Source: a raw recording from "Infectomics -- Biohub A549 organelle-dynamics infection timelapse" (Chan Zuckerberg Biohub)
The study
Live A549 human lung adenocarcinoma cells carrying fluorescent reporters are imaged in 3D over time on Mantis, a correlative label-free and light-sheet microscope. With this marker, 45 fields were filmed with dengue virus at MOI 5 and 9 as uninfected controls; fields of one well can overlap and are not independent replicates.

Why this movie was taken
It is one of the dengue fields in a collection on organelle dynamics during infection, not chosen for what it shows, so it may be uneventful. Left: fluorescence, green = TOMM20 (mitochondria), magenta = pAL40 (viral infection reporter). The record does not explain pAL40; from general knowledge, flavivirus sensors of this kind are anchored in the endoplasmic reticulum and move into the nucleus once cut by the viral protease. Right: label-free phase of the same field, one plane. 67 frames, 30 min apart, 4 to 37 h after infection (taking the archive's time as the first frame); 0.227 µm per pixel. Fluorescence is a projection that may not span the whole cell depth, reduced in size, with gamma 0.7 and fixed contrast; the brightest parts can saturate. No correction for bleaching, drift or focus was added.

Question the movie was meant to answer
Do the infection reporter, the mitochondria and the cells' appearance change over this period, and if so, when and in which cells?

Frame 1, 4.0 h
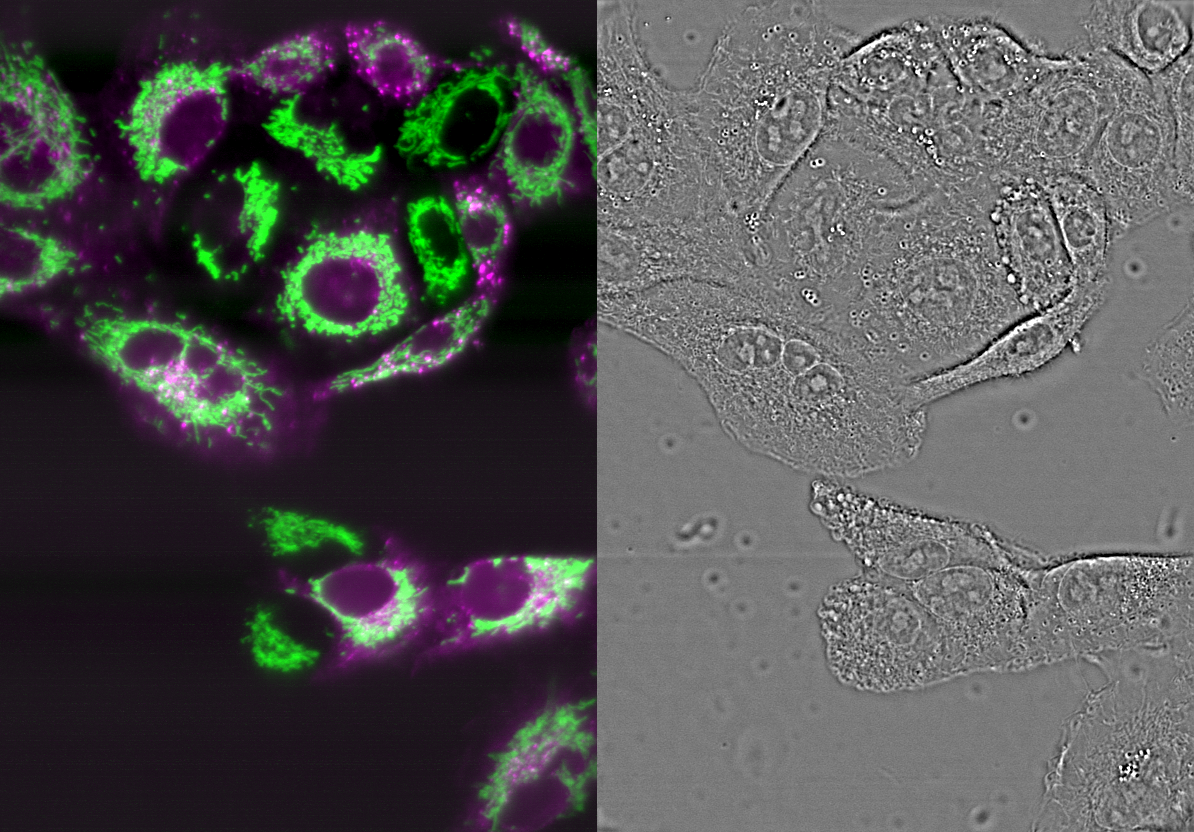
These A549 lung epithelial cells are adherent and spread, in an island beside open substrate. TOMM20, a receptor of the mitochondrial outer-membrane import machinery, outlines each cell's mitochondria. Dengue enters by endocytosis, and its RNA is translated and copied on remodelled ER membranes. There the viral NS2B-NS3 protease cuts the polyprotein and, if pAL40 works like similar sensors, would also release the reporter into the nucleus. In other studies dengue alters mitochondrial fusion and fission, so shape is worth following here.

At 4 h, most cells look healthy: they are flat, with intact nuclear outlines and clear nucleoli. Their mitochondria gather around the nucleus, as short, dense rods in one large round-nucleus cell and as long peripheral tubules in the neighbouring multinucleate cell. Reporter expression is uneven. Several cells show TOMM20 with almost no pAL40, so they could be infected without reporting it. Others carry pAL40 in a perinuclear haze and bright puncta, perhaps ER-rich regions or lysosomes. Some nuclei, notably in two cells of the lower group, already hold diffuse signal. This early, it is more likely baseline leakage or uncut reporter over the nucleus than strong protease activity, although early cleavage cannot be excluded. Infection would be supported by a later nuclear rise above each cell's own baseline.

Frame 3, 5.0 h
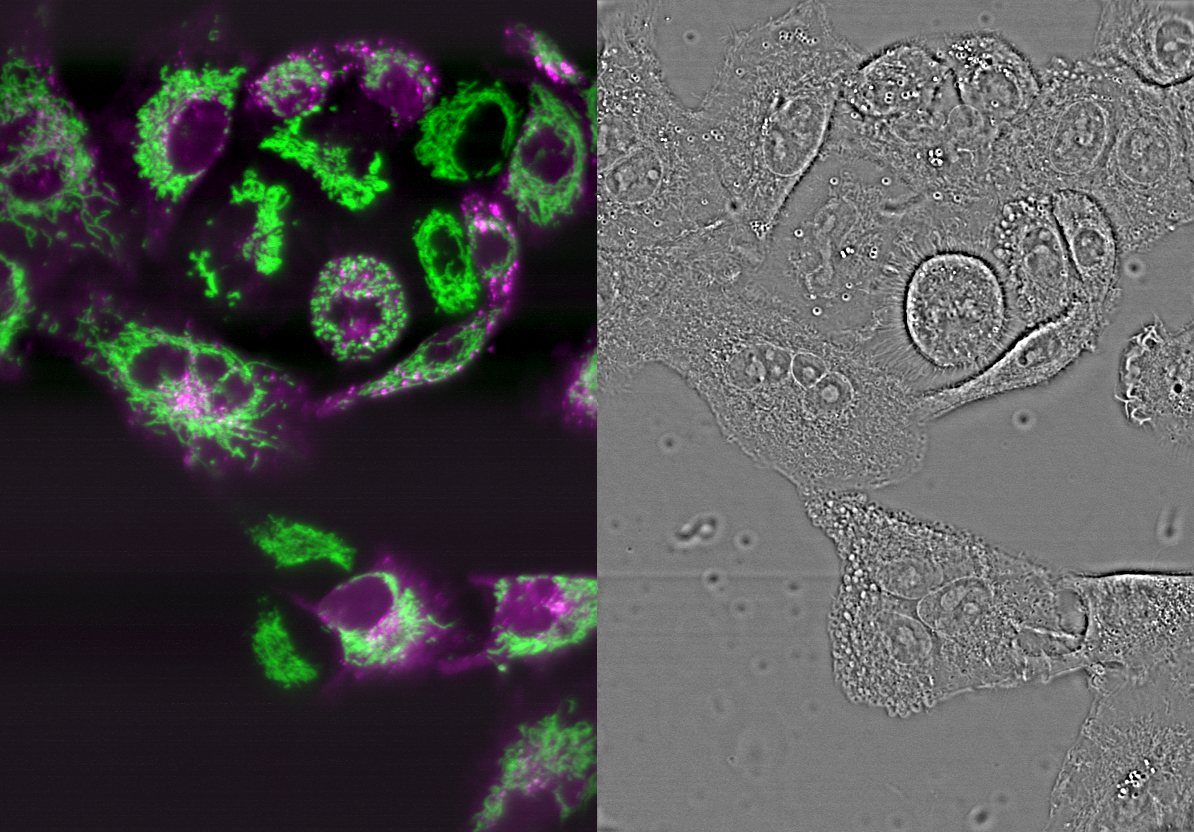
The large round-nucleus cell in the island has entered mitosis, the clearest event of this hour. It was still flat at 4.5 h, with its mitochondrial ring drawn slightly inward. By 5.0 h it is a sphere tethered by radiating retraction fibres, with dense central material that is probably condensed chromosomes. Its TOMM20 signal has changed from a packed ring of rods to separate dots throughout the cytoplasm. In other cells CDK1 activates DRP1 at mitotic entry, so this fission, and perhaps the short rods at 4 h, more likely reflects division than dengue. Its smooth nuclear pAL40 disc is now patchy and ill-defined, as expected if the nuclear envelope has opened; its nuclear signal cannot report cleavage until nuclei re-form.

Elsewhere, cells mainly migrate: the lower group spreads and reaches the island while parting partly from its right-hand neighbour. No interphase nucleus gains convincing pAL40, so reportable infection remains undetected.

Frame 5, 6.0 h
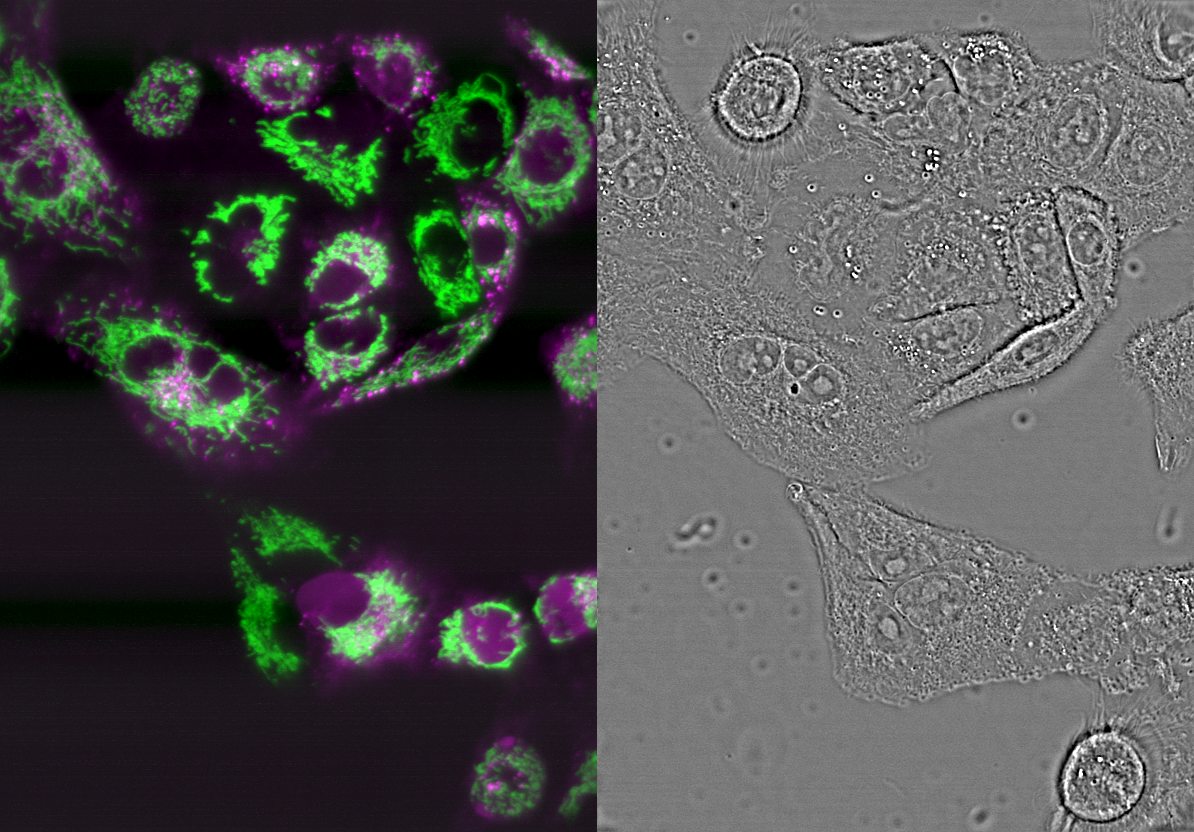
The A549 cells are still cycling: one division has finished and others have begun. The cell that was spherical at 5.0 h had split into two daughters by 5.5 h, still carrying separate TOMM20 dots. By 6.0 h both had flattened, with mitochondria linking into denser, partly tubular networks around smooth nuclei. This recovery supports mitotic fission rather than dengue damage; in other cells DRP1 activity falls and fusion resumes at mitotic exit.

The lower group's right-hand neighbour was replaced by two small round cells, now re-spreading, so it probably divided too. Two more flat cells, at the island's upper edge and below that neighbour, have rounded on retraction fibres with dotted TOMM20 and no blebbing, favouring mitotic entry over death.

pAL40 refills the daughter nuclei smoothly, suggesting a diffusible or imported pool that needs no viral cleavage. The lower group's reporter-rich nucleus looks slightly brighter, too little to call infection, but worth following.

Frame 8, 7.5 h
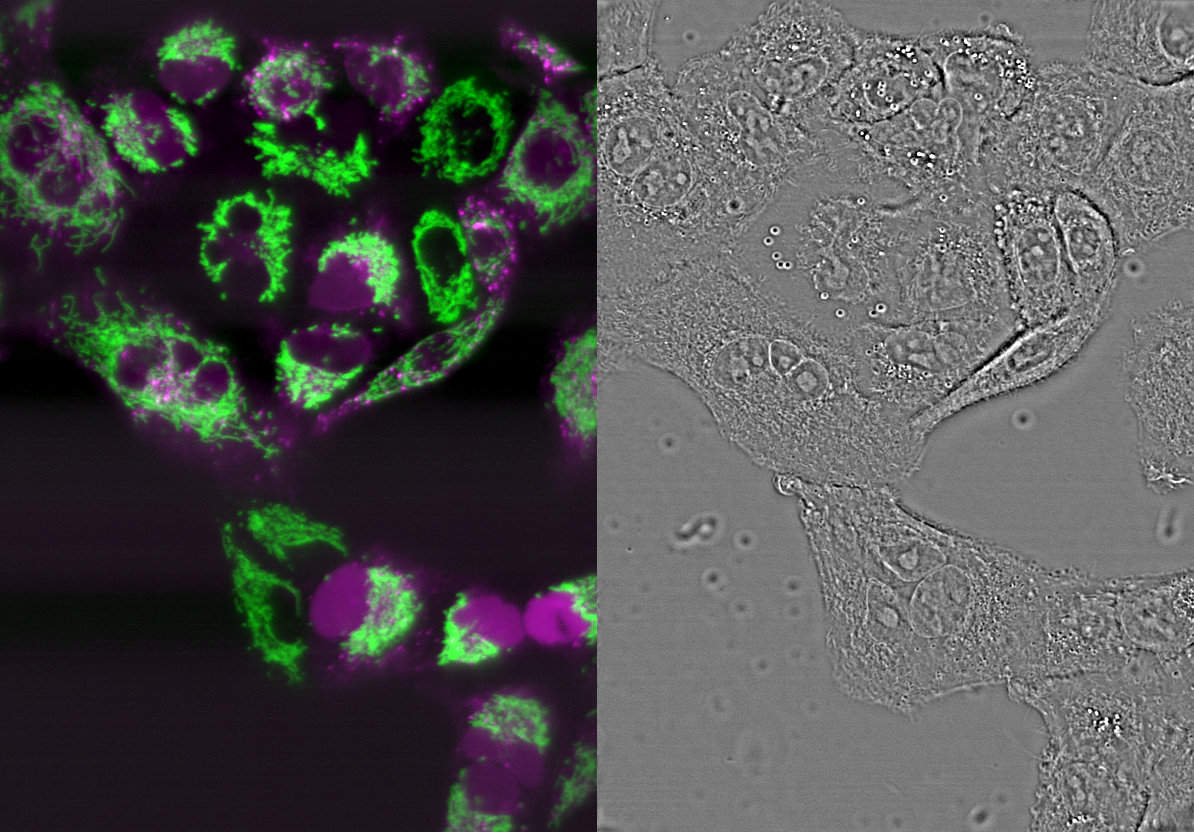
Both rounded cells have completed division, supporting mitotic entry over death, and the recent daughters are now rebuilding interphase. Each pair has separated by 6.5 h and flattened by 7.5 h, while TOMM20 dots give way to denser networks. In at least three sister pairs the nuclei face one another, with mitochondria mostly on the far sides. This mirror symmetry probably reflects mitochondria gathering along microtubules near each daughter's centrosome, left on the pole side by the spindle, rather than virus-driven clustering.

pAL40 progressively fills most daughter nuclei, most strongly in the lower group's right-hand sisters, where the brighter nucleus triples between 6.0 and 7.5 h. Post-mitotic import could start this, but uninfected daughters in the same experiment refill only faintly and then fade, so a pool of cut reporter is now the likelier source in the brightest pair. The lower group's reporter-rich nucleus also gains about half over its early level without dividing, which points the same way. Early protease cleavage is therefore plausible in these cells, though not proven. Undivided cells with little pAL40 show no comparable nuclear gain and could still be infected unseen.

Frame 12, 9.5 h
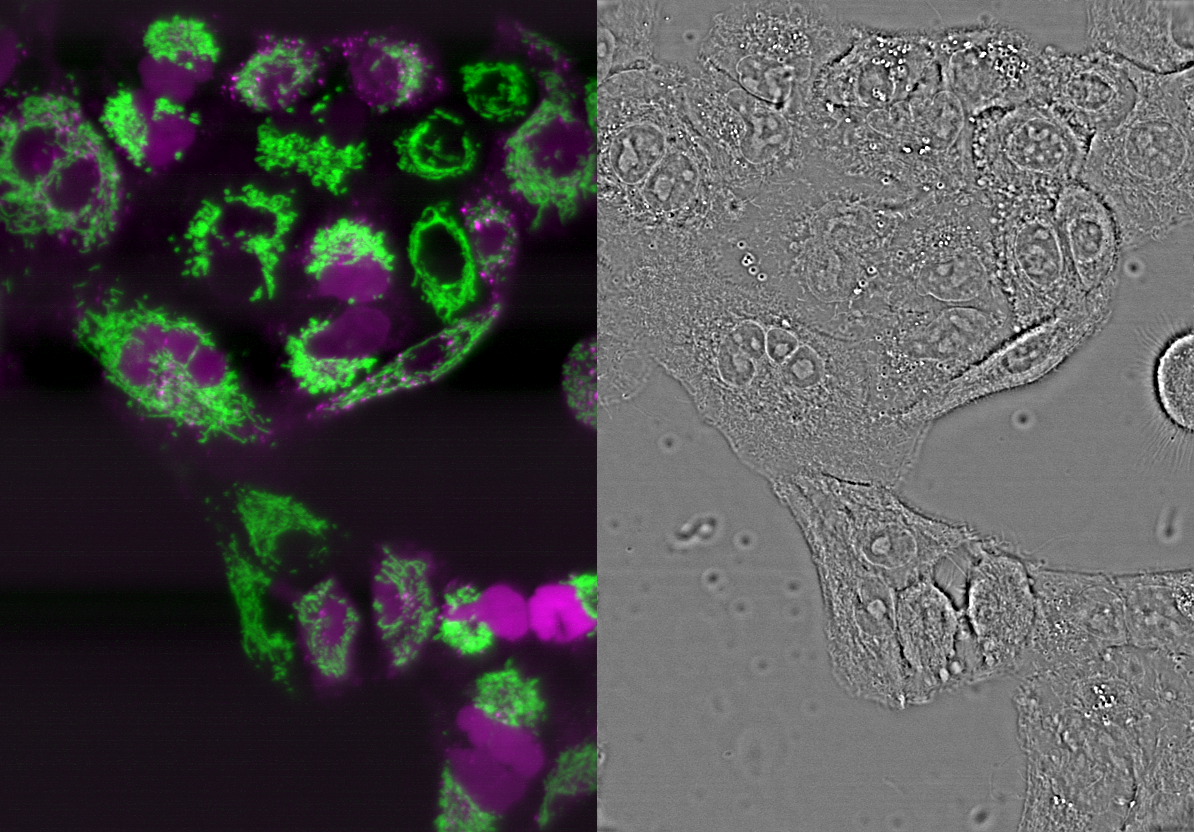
The A549 cells keep dividing, and pAL40 is still rising in some daughters born earlier and in undivided cells. The lower group's reporter-rich cell, flat at 8.5 h, rounds by 9.0 h as its bright nuclear pAL40 fades and spreads. By 9.5 h it is two daughters with dim, still-refilling nuclei and short, separate TOMM20 elements. Its nuclear signal had doubled from its 4 h level before it rounded, so mitosis cannot have caused that rise; early cleavage can.

A reporter-poor cell at the island's upper right also rounds at 8.0 h and has divided by 8.5 h. Its daughters' nuclei stay dark although TOMM20 rings re-form, so division alone does not create nuclear signal; reporter must be present. The cell across the gap is spherical on retraction fibres with dotted TOMM20, probably entering mitosis.

The lower group's right-hand sisters brighten further, and the pair below them gains too, while the island's central daughters change little. The trinucleate cell, which does not divide, roughly doubles its nuclear pAL40. Over the same hours nuclear signal falls in uninfected fields, so leaky synthesis and import fit less well than early protease cleavage. No mitochondrial collapse or cell damage accompanies it.

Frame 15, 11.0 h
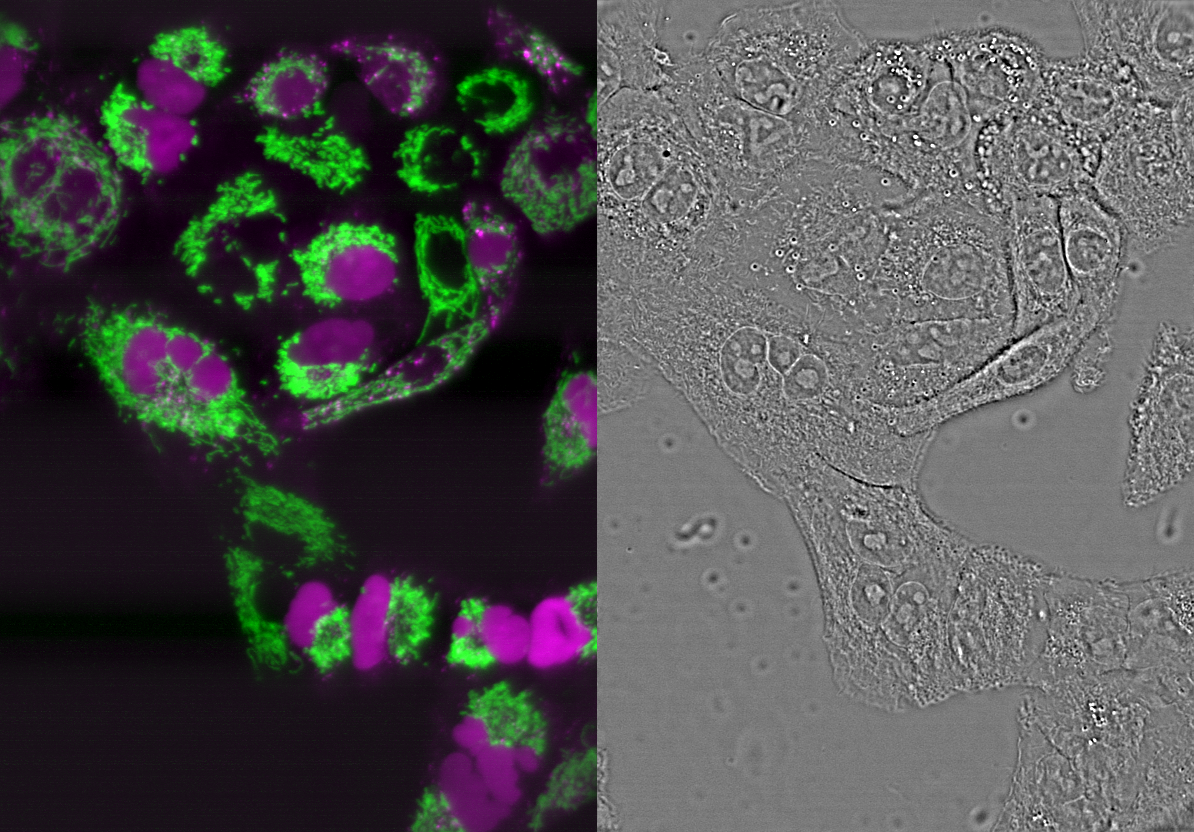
The lower group's newest daughters have rebuilt interphase nuclei and reimported pAL40. Their dim nuclei at 9.5 h fill clearly by 10.0 h and intensify further by 11.0 h. Because their mother already had bright nuclear reporter, most of this fast rise is probably existing soluble reporter returning through a closed nuclear envelope; it does not require new cleavage. Their TOMM20 elements have gathered into dense juxtanuclear networks, as expected after division.

The cell across the gap is a spreading cell with a reporter-filled nucleus by 10.5 h. It probably completed mitosis, although the division and any sister are not visible.

The upper-left sisters and the island's upper central daughter also gain nuclear pAL40, and the undivided trinucleate cell gains about half as much again, reaching over three times its 6 h level. That rise cannot be post-mitotic refilling, so cleavage is likely there. Its timing fits another dengue protease reporter, which began entering nuclei about 8 h after infection [PMC9640912]. By contrast, the elongated edge cell keeps reporter puncta around a dim nucleus, consistent with mostly uncleaved or sequestered reporter. No mitochondrial collapse or cell damage appears.

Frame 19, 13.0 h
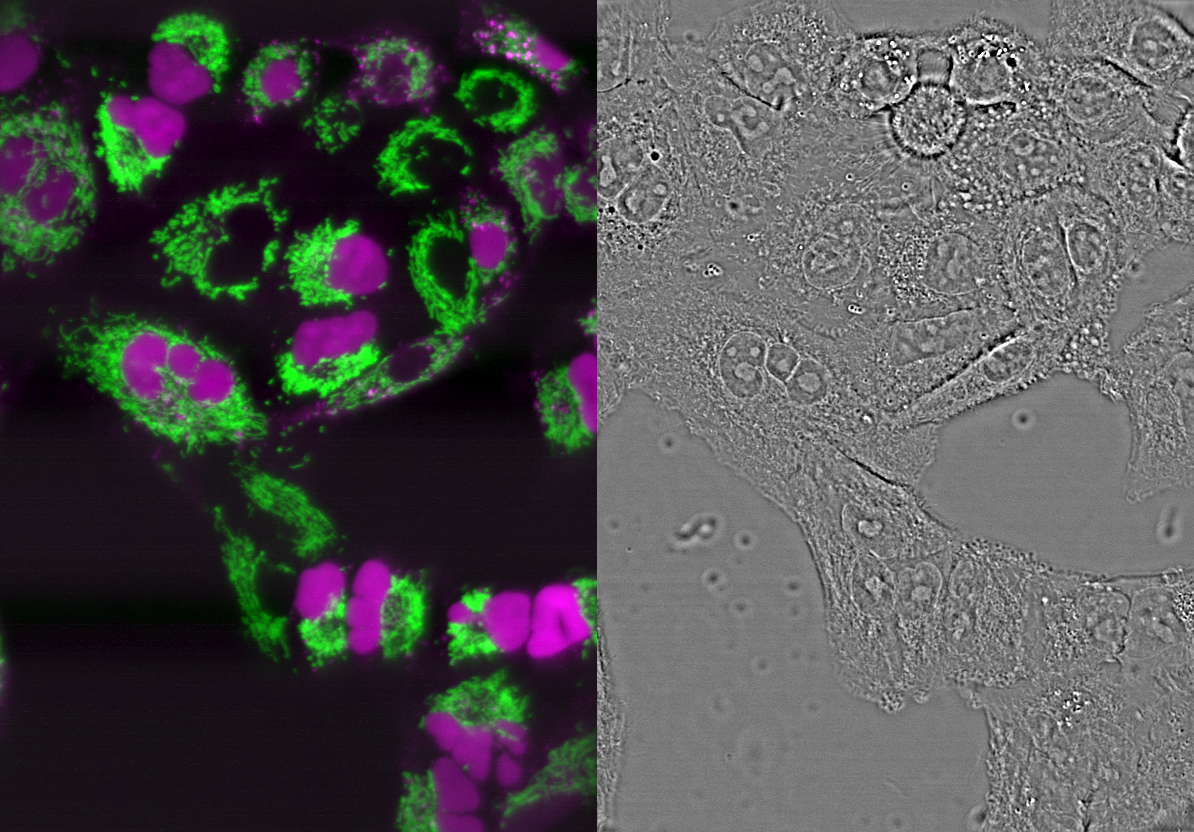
Undivided A549 cells now give the clearest evidence so far that reporter is being released. The trinucleate cell's nuclei brighten steadily from 11.0 to 13.0 h, continuing their earlier rise, and the small edge cell beside the island's upper right turns from a hazy nucleus among puncta into a compact, bright one. Neither divided in this interval, so refilling after mitosis cannot explain the rise. Nuclei in uninfected fields of the same experiment stay dark over these hours, so NS2B-NS3 cleavage at replication sites on the ER is the likeliest cause, although protease activity itself is not imaged. The elongated cell below also carries reporter, yet its nucleus stays dim, so the gain is cell-specific rather than a general brightening.

Cycling continues: the large cell at the upper right edge had become two small round cells by 11.5 h and these were spreading by 12.0 h. The reporter-poor upper cell was flat at 12.5 h and is now spherical, with sparse TOMM20 dots, probably entering mitosis. The brightening cells keep intact TOMM20 networks and flat bodies, so any early infection has not visibly damaged their mitochondria.

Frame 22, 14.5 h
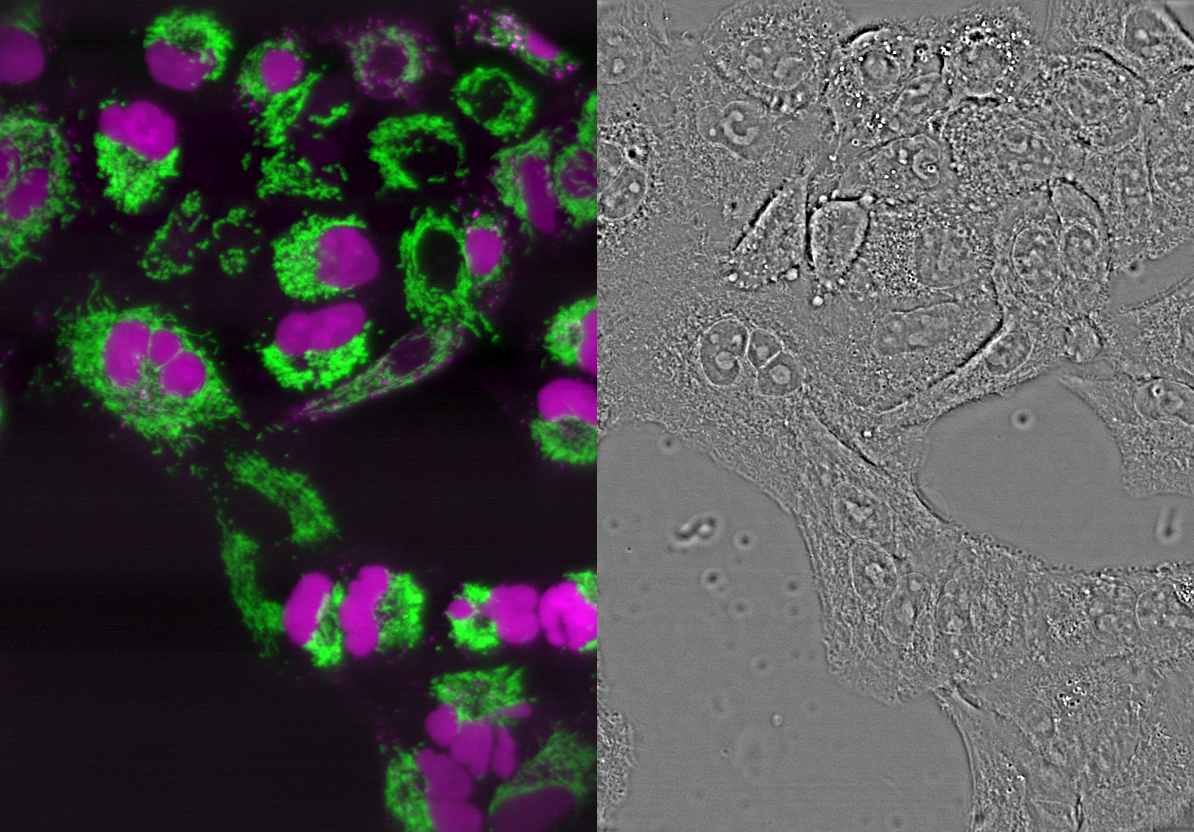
Reporter-poor A549 cells are still completing mitosis, so whatever infection they carry is not stopping the cell cycle. The upper spherical cell has split by 13.5 h, and its daughters spread as their TOMM20 dots become short tubules. The large cell below is flat at 13.5 h, contracted at 14.0 h and two daughters by 14.5 h. Its perinuclear mitochondria disperse into sparse dots, repeating the mitotic pattern. The upper pair's nuclei gain at most a faint trace of pAL40, again suggesting that nuclear filling needs an existing reporter pool.

The trinucleate cell and the small edge cell keep their nuclear pAL40 but gain little more, so the possible cleavage signal is sustained rather than surging. An elongated nucleus at the upper right fills gradually; it may belong to a daughter from about 11.5 h, which would make import sufficient. The elongated edge cell's nucleus remains dim. Reporter-filled nuclei in the lowest cells are strongly lobed, but the cells stay flat with intact mitochondria, which argues against apoptotic fragmentation.

